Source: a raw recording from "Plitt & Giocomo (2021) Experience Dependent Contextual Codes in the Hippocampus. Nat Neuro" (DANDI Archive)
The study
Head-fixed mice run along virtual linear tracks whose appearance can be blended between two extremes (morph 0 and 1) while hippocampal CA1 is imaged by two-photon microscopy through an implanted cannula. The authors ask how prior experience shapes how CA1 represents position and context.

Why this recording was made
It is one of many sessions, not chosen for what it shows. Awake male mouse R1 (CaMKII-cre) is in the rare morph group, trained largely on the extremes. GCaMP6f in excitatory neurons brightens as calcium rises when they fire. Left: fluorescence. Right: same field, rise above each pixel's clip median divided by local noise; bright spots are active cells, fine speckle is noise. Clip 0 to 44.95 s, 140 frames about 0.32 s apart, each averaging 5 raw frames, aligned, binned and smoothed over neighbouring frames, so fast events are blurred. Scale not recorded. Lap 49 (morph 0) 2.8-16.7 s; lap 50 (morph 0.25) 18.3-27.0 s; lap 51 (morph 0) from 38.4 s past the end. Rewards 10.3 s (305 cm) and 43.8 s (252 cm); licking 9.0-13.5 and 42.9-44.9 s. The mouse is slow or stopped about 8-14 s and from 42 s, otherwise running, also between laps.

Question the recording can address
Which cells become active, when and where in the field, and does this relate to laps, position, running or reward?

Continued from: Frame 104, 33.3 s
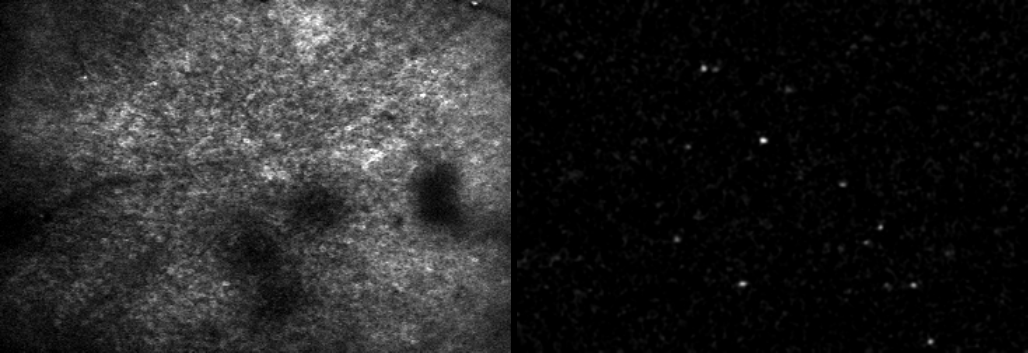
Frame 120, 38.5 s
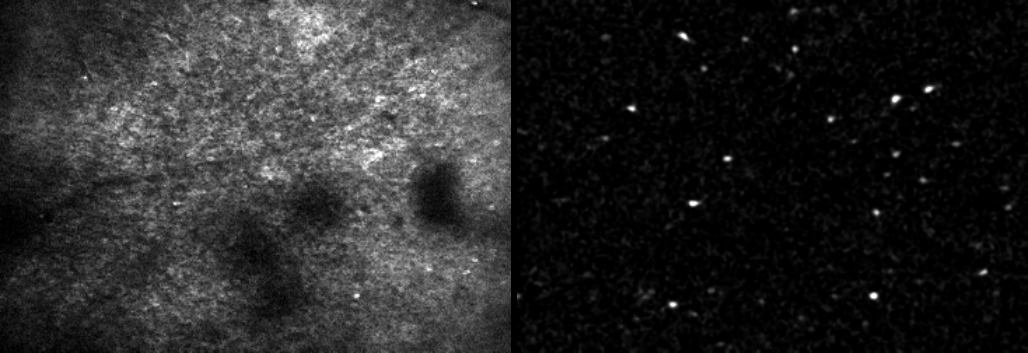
CA1 stays sparse and slow through the end of the between-lap run, then recruits a broad set as lap 51 (morph 0) begins at 38.4 s. A lower-left cell holds its signal from 34.3 to 36.2 s, a left-sided one joins at 35.6-36.9 s, and another left-sided cell leads by 37.5 s. All three are cells that fired at the start of the clip, before lap 49, so part of the pre-lap activity repeats. None fired in the short gap before lap 50; a link to time in the gap, to its scenery or to the coming context is possible.

Two upper-left cells fire twice within this gap: one flares at 31.4 s and again at 34.9 s, and the left member of the upper-left pair, strong at 30.4 s, brightens again at 37.5 s. This suggests a recurring input rather than a single elapsed time.

By 38.5 s about a dozen cells are strong, including two at the upper right and one right of the lower patch. About half also fired around lap 49's start, among them the lower member of its leading pair beside the large patch, so the morph 0 opening is returning. Many appeared after 37.5 s, but just 0.1 s into the lap, smoothing prevents separating anticipation from early place fields. Running alone does not explain the surge.

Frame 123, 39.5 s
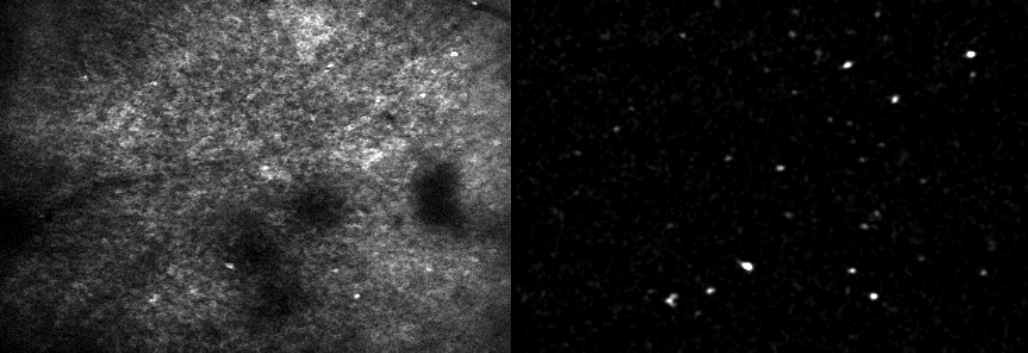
CA1 replays the opening of lap 49 as the mouse runs through the first 1.1 s of lap 51, also morph 0. Lap 49's leading pair beside the large dark patch fires again and peaks at 38.8 s, the upper member more weakly than before, and the cell that fired beside the lower patch at the start of lap 49 is now strongest here, also in raw fluorescence. Of 18 cells strong at 38.8-39.1 s, 11 had fired around lap 49's start, whereas none of lap 50's earliest strong cells had.

The order is again staggered. The right member of the upper-right pair is weak by 39.1 s; several others, including the leading pair, peak at 38.8-39.1 s and are faint by 39.5 s. The cell at the lower patch's left edge appears at 38.8 s, two near the top and right strengthen alongside, and another below the gap is clear only at 39.5 s. A different cell below the gap stays active throughout, probably with a wider field or longer burst.

Return of the same cells in the same order at the same positions favours place fields in a context-specific map over a lap-onset response, which lap 50's start should also have evoked. A few strong cells are new, as expected from lap-to-lap variability.

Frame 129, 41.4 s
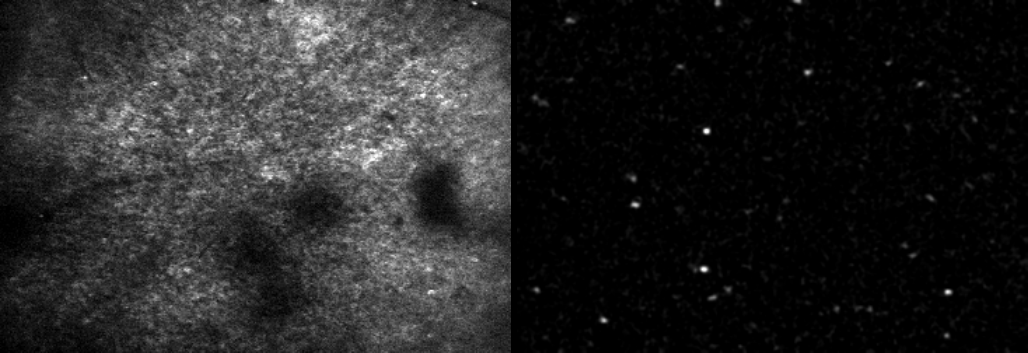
CA1 continues lap 49's sequence as the mouse runs to 3.0 s into lap 51, still ahead of licking and reward. Of 23 cells strong between 39.8 and 41.4 s, 18 had been active over the matching stretch of lap 49, while only three fired anywhere in lap 50. The population at 40.4 s most resembles that at 4.9 s, with the mouse near 125 cm both times.

The cell at the lower patch's left edge decays steadily from 39.8 s and is almost gone by 41.1 s, as calcium clears once spiking wanes. A lower-left cell or tight pair peaks at 39.8-40.1 s and is faint by 40.7 s, while the upper-right cells fade by 40.4 s. Several brief cells bridge the gap at the right edges of the lower and middle patches around 40.4-40.7 s. One above and left of the middle patch, strong by 40.7 s, outlasts them, and by 41.4 s others stand out left of the lower patch and below the large one. These last include the two strong left-sided cells of lap 49 at 6.1 s, returning in the same order.

This repetition is much stronger evidence for place fields than the relay of a single lap. The mouse ran at similar speed both times, so elapsed time is not yet excluded.

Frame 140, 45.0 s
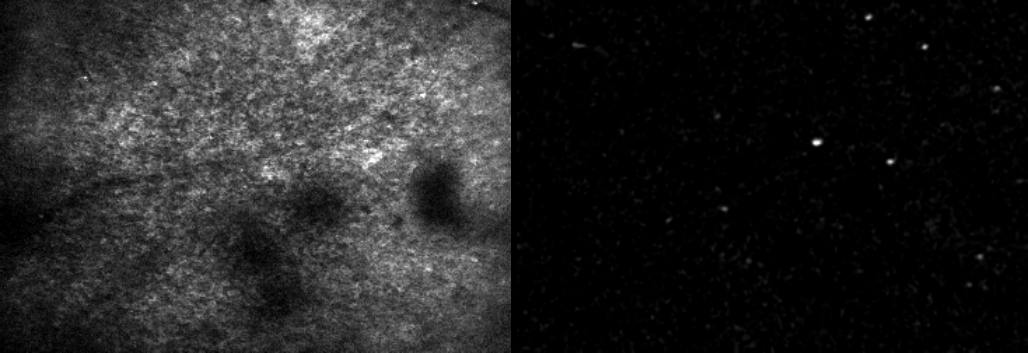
CA1 leaves lap 49's sequence as the mouse slows, licks and is rewarded in lap 51. The cells left of and beside the lower patch, strong at 42.0 s, weaken by 42.7 s, and an upper-right cell repeats its lap 49 firing near 235 cm; after that, the match fades. With the mouse held near 250 cm, the cells that came next in lap 49, at 270 cm and beyond, do not appear on schedule, so the sequence follows track position rather than elapsed time.

One cell left of the middle patch then dominates: it rises at 42.0 s, is bright even in raw fluorescence from 42.4 to 44.0 s, and is nearly gone by 45.0 s. Its rise precedes licking (42.9 s) and reward (43.8 s), and it fades while licking continues, so consumption is a poor fit. It was silent in lap 49, both when the mouse ran through this stretch and when it slowed further on, so neither place nor slowing alone is enough; a combination, or lap-to-lap variability, is more likely.

Cells above the middle patch and above the gap emerge around reward and outlast it. None of the 15 cells strong here fired around lap 49's stop: its cell below the middle patch stays silent, and the upper-right cells are different ones. Reward, licking or stopping is therefore not sufficient to recruit them, though one trial cannot settle it. The clip ends too soon to test the later lower-right cell fully.

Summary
CA1 excitatory neurons receive entorhinal and CA3 input and fire in brief bursts; calcium enters and GCaMP6f brightens, then dims as calcium is cleared. At any moment only a few to about twenty scattered cells were strongly active, and the set changed every second or two while the mouse ran. In lap 49 (morph 0), activity passed from cell to cell from 2.9 s until the mouse slowed near 8 s. During the stop, licking and reward, the relay gave way to two sustained cells (about 11-13 s), then resumed with running at 14 s. Lap 50 (morph 0.25, 18.3-27.0 s), without a reward or stop, kept a brisk relay, but with different cells. Between laps, firing grew sparser and more prolonged in the long gap (about 29-37 s). Lap 51 (morph 0) then repeated lap 49's sequence, cell by cell, from 38.5 s to about 42.5 s, and departed from it as the mouse slowed for its second reward. Position-tuned firing in a context-specific map best explains this.

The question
Largely yes for position, partly for context and reward. Of 35 cells strong in the first 210 cm of lap 49, 23 were active again in lap 51 within 40 cm of the same place, and none in lap 50. The population correlation at matched positions averaged 0.51 between laps 49 and 51 over the first 275 cm, peaking near 0.76, and about zero between laps 49 and 50. The cells are scattered, with no clear anatomical order. Running alone cannot select them, since they fall silent while running continues. Elapsed time fails too: when the mouse was held near 250 cm in lap 51, the cells that fired next in lap 49 did not appear. The change in lap 50 fits remapping to the altered appearance; another recording from this mouse also shows matched late-track activity on two morph 1 laps but not between morph 0 and 1. One lap at 0.25 cannot exclude spontaneous map switching. The cells active around lap 49's stop did not fire around lap 51's reward, so reward, licking or stopping is not sufficient for them.

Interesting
First, lap 50 shared almost no cells with the morph 0 laps at matching positions, although its nominal morph lies nearer 0 than 1. CA1 may have treated it as a separate context, perhaps even as the other extreme. Confidence is high for the difference, low to moderate for its cause. Comparing many laps at 0, 0.25 and 1 would test this.

Second, lap 51 left lap 49's sequence where the mouse slowed, and a new cell left of the middle patch dominated (42.4-44.0 s). It had been silent at the same place in lap 49. It may combine place with slowing or expected reward; in other work some CA1 cells fire relative to reward (PMC12229899). Confidence is moderate for the departure, low for its meaning. Moving the reward over many laps would test it.

Third, three left-sided cells fired both before lap 49 (0-2 s) and in the gap before lap 51 (34-38 s), but not in the short gap before lap 50. They could reflect time in a long gap, its scenery, or anticipation of the coming context. Confidence is high for the repetition, low for the cause. Varying gap length and the next morph independently would separate these.

